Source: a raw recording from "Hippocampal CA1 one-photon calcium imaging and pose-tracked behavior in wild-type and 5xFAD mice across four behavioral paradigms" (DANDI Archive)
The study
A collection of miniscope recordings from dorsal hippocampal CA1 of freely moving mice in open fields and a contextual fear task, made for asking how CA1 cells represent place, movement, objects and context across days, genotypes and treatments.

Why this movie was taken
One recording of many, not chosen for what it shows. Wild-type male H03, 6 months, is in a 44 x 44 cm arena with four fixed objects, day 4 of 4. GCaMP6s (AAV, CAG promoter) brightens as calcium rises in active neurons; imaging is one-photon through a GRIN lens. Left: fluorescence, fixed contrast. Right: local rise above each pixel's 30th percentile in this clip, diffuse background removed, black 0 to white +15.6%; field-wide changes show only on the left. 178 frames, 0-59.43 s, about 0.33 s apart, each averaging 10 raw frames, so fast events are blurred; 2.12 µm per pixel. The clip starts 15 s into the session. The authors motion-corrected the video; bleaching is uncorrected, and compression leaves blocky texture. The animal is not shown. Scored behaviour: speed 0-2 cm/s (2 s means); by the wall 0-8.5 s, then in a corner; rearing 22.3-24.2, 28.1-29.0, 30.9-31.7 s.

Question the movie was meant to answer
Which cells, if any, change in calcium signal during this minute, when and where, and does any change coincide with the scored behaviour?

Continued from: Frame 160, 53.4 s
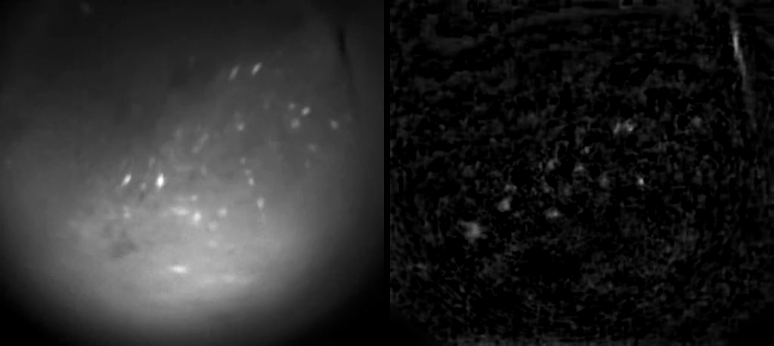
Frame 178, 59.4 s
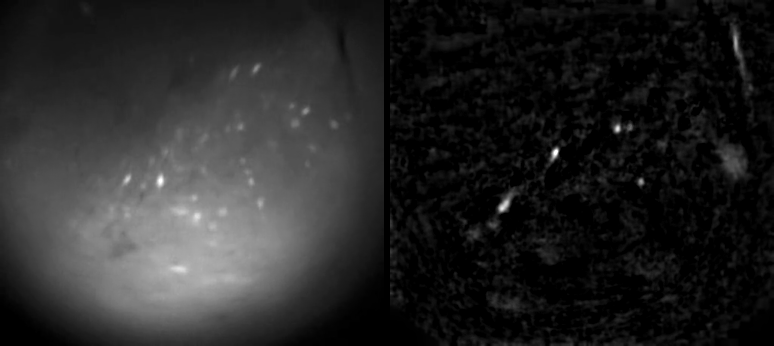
The population stays quiet for about two seconds, then separated neurons fire again, with no rear scored and the mouse still in its corner. A compact neuron in the sparsely labelled tissue is at background at 55.4 s, bright by 56.4 s and mostly dim by 58.4 s, as expected for a burst followed by calcium clearance. Its sharp onset while other cells stay weak suggests that reduced firing caused the lull.

A mid-field cell, modestly active from 55.1 s and distinct from the recurrent compact one, becomes very bright by 58.4 s, in the same step as one toward the vessel. Its thin tail appears at 55.4 and 58.4 s and fades while the soma stays bright, possibly a dendrite. By 59.4 s the cell beside the dark patch that fired at 36.6 and 42.0 s jumps again. Shared input could link these onsets, but chance remains possible. Brief lower-tissue haze and a later vessel-side patch could be neuropil or out-of-focus cells.

Across this minute, cells take turns, yet their onsets bunch more than independent timing would predict, and whole-field fluorescence swings by about a fifth. No consistent link of single cells to place or rearing is established.

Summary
Individual CA1 neurons, probably mostly pyramidal, fire in bursts. Calcium enters and GCaMP6s brightens, then dims over seconds as calcium is cleared. Over this minute a small, changing subset was active while the mouse barely moved. About two dozen cells started above their own reference, although early bleaching may inflate some. Cells then switched on in turn, but their onsets bunched around 6.4, 24.5, 32-34, 36.3-37.6 and 40 s, more than independent timing would predict. Beneath them, fluorescence rose across the whole labelled tissue: by about 9% to 9.4 s, and by about 18% and 23% above its level at 30.6 s at 34.2 and 37.9 s, returning to that level by about 44 s. The image did not shift and steadily bright cells kept their width, so motion or focus is an unlikely cause; neuropil and out-of-focus activity, or blood volume, could be. From 36 to 53 s, activity passed between neighbours beside the dark patch and reached mid-field and the vessel. One cell there stayed bright from 42.3 to 48 s while slowly dimming. Activity nearly died away by 53.4 s, then resumed in a few cells by 59.4 s.

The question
The movie answers this partly. Which cells changed, and when, is clear for the strongest: the compact mid-field cell (18.8, 24.8, 33.2, 35.9, 51.7 s), the recurrent cell beside the dark patch (21.2, 26.5, 30.2, 37.6, 45.0, 49.0 s), the vessel-side row (32-35, 41.0 s), the tissue-edge cell (33.9 s) and sparsely labelled cells (4.4, 8.1, 33.9, 36.9, 56.4 s). Coincidence with behaviour is suggestive at best. Whole-field fluorescence rose during each rear, by about 6%, a little, and 10%, and more cells switched on after the first and third. But the largest rise, at 37.9 s, had no rear, the rise near the corner switch began about 3 s before it, several cell onsets preceded rears, and another nearly still mouse in this dataset showed swings of similar size with no scored rear. One place switch, three rears and almost no locomotion cannot separate a link from chance.

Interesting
1. Vessel-side neurons lie in a row and light up in staggered fashion (32-34.2 s), with different members active at 41.0 s. They could share input, or simply be neighbours within the cell layer; other work finds no clustering of CA1 place tuning [PMC12933062]. That several cells are involved is fairly sure; shared input is a guess. Source-extracted traces at full frame rate, compared with time-shuffled data across sessions, would test it.

2. The compact mid-field cell shows no rise by the wall until about 8 s, then becomes active repeatedly in the corner. It could be tuned to this corner, as CA1 place cells can keep coding location in a still animal [PMC13400744], or be recruited by repeated ripples. Recurrence is fairly sure, the cause unknown. Returning the mouse to the corner and recording hippocampal field potentials would separate these.

3. The whole-field rises at 34.2 and 37.9 s coincide with the most in-focus cells being active. They could sum the calcium of many unresolved cells and axons under a common drive such as arousal, or reflect blood volume. That they are broad and follow the labelled tissue is clear, the source uncertain. A calcium-independent reference channel, with pupil or head-movement tracking, would separate these.

